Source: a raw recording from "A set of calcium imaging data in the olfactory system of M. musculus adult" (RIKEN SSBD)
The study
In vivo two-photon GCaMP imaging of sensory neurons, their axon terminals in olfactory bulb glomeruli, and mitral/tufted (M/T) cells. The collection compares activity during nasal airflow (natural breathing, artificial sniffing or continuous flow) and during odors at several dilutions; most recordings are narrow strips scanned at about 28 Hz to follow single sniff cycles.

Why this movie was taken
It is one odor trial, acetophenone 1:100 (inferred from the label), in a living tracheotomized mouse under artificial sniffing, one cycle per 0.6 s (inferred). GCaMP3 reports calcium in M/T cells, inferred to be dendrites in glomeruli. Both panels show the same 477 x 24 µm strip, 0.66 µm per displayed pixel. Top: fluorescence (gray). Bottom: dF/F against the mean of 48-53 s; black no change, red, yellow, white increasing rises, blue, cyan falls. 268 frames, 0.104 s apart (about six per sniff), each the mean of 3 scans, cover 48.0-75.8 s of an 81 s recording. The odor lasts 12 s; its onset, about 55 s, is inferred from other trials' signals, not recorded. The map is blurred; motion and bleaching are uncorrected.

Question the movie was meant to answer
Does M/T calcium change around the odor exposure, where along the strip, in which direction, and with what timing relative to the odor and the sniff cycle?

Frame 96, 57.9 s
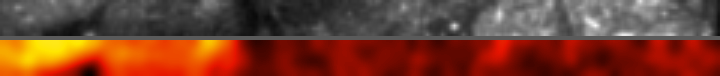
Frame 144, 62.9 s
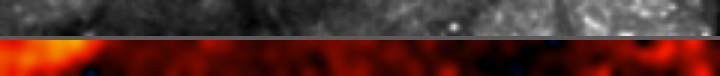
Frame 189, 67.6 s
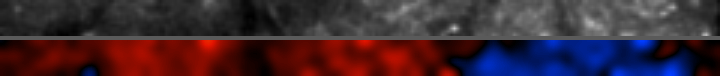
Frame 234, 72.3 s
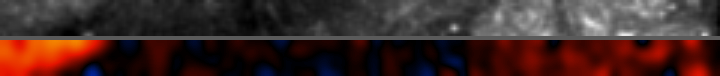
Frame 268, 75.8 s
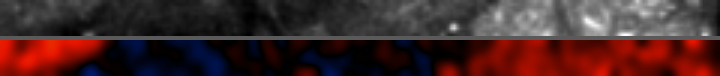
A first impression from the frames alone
A glomerulus that barely followed airflow before odor stays strongly sniff-paced for about 8 s after the expected offset. Seen: after the pause, far-end calcium returns to well above reference, remains pulsed by each sniff and fades slowly, still raised at 75.8 s. Before odor the same dendrites swung by only a few percent. The return is confined to the odor-responsive area. Inference: odorant may linger in mucus or tubing, sensory neurons may discharge after strong exposure, or the odor may have temporarily raised airflow sensitivity or M/T excitability. The last would be a short memory of the stimulus and differs from simple residual odor.

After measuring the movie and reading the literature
Smell response skips one sniff, then returns
In 4 of 4 repeats in one field of view, when a strong 12-second smell ended, one relay station of the mouse smell system gave no smell-sized response for one sniff, then responded strongly to each sniff for at least seven more seconds; lingering odor is the simplest cause but was not measured.

What could not be tested comes first. No odor or flow trace, blank, other odor or sensory-terminal movie was available, and the source paper could not be read. The cause is therefore inferred. All counts are trials of one field, probably one mouse.

Seen, in 4 of 4 trials: the left-end mitral/tufted glomerulus follows clean-air sniffs weakly (5-7% peak to peak), odor sniffs strongly (34-39%), and sniffs after odor almost as strongly (32-37% at 69-72 s). The tail fades with a constant of 6.5-8.8 s and is still 19-30% above reference when the movie ends. The reader's main observation holds.

The pause lasts one sniff. The right-hand glomeruli keep beating, so artificial sniffing did not stop. In 4 of 4 trials the left glomerulus lacks one odor-sized rise, then steps up by 37-42%. The trough comes 12.60 s after response onset in every trial. A control limits this: a normal or doubled clean-air response would be hidden on the falling signal, whereas an odor-sized one would show. I therefore do not claim silence to air. The fall is fast (tau 0.31-0.35 s), so the later signal is new input at each sniff.

The after-effect is not confined to this glomerulus. R1 and R2 pulses are enlarged after odor in 4 of 4 trials with no measurable decline, while a neighbour that responded strongly to odor returns to baseline. R1 and R2 also responded to odor onset.

My reading is residual odor plus sensory adaptation, about 60%. The nearest paper opened, with artificial inhalation, attributes small post-odor transients to incomplete clearance. Peripheral adaptation to prolonged odor and M/T sensitivity to concentration steps are known. Against my reading: the gap needs adaptation as an extra assumption; R1/R2 do not decline as L does; and L's sniff lag after odor exceeds the odor value, so phase does not help. M and C rise during the skipped sniff, which fits bulb inhibition equally well. A valve event or changed airflow remains open. A large airflow gain in L is disfavoured by the first post-odor sniff, a small one is not.

Could processing have made it? Averaging three scans (0.104 s) and blurring limit phase and small pulses, but cannot remove one odor-sized sniff in L while M and C rise and R1/R2 keep pulsing. Lateral shift of L between late odor and tail is 0.20 px or less. The movie ends at 75.8 s, so the tail's end is not seen.

The tail itself is ordinary. What is left as new is the repeatable one-sniff gap and the unfading R1/R2 enlargement, in one field.

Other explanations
All causes are untested.
1. Delivery: the valve gives one nearly clean sniff, then odor leaks or is drawn back, or nasal flow differs after the switch (about 15%). For: fixed 12.60 s in 4/4; more flow would enlarge R1/R2 pulses. Against: nothing direct. Needs PID and flow records.
2. Bulb inhibition of L at offset, then rebound (about 13%). For: M (14-19%) and C (10-14%) rise during L's skipped sniff in 4/4. Against: odor-sized sniff responses for over 7 s is long for rebound; M and C rises may be ordinary offset responses.
3. Raised airflow gain or short stimulus memory (about 9%). For: R1/R2 pulses enlarged in 4/4 without decline. Against: a gain of about x6, needed for L's tail, would have shown in the first post-odor sniff in 4/4 and did not; a gain of x1-2 there cannot be excluded.
4. Autonomous sensory after-discharge (about 2%). Against: strong sniff locking and a gap.
5. Motion, focus, bleaching, slow indicator or averaging (about 1%). Against; opposite changes at the same instant in L and in M and C.

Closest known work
Nearest, opened: PMC6597857, two-photon GCaMP imaging of M/T cells under artificial inhalation; says small transients right after odor 'likely reflect incomplete clearance of odorants from in front of, or inside, the nasal cavity'. Same: post-odor M/T responses tied to inhalation. Differs: 0.25 Hz, small transients, and no skipped sniff in the passages read. Left as new: the reproducible one-sniff gap before an odor-sized tail, and non-declining enlargement of neighbouring airflow-driven pulses, both in one field.
PMC6397952 (opened): mouse M/T spikes signal concentration steps between sniffs; differs in being awake and in having no long tail.
PMC4585128 (opened): glomerular habituation after 30 s odor, attributed mainly to the sensory neurons; cites Lecoq 2009 (PMC6666444, not readable).
PMC3578271 (opened): juxtaglomerular offset responses, like M's bump.
PMC5960692 (opened): fly calcium responses outlasting a PID-checked odor offset.
PMC5719977 (opened), PMC4219419, PMC4254087: passages read had no such tail. PMC11908152 and PMC10957668: no match to the words searched. PMC3098702 was not readable.

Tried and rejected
Claim that the skipped sniff is silent even to clean air: withdrawn after simulation. Slow GCaMP decay as the tail: rejected, tau 0.31-0.35 s in the gap. Missed ventilator cycle: rejected, R1/R2 keep pulsing in 4/4. Sniff phase as a separator of air and odor drive: inconclusive, partly against. Drift, saturation, repeated frames: not the cause. Absolute dF/F from the gray panel not used, its black level inflates values about 2-3 fold. Scripts that failed: registration (redone in 15 and 37) and colour decoding (redone in 18).

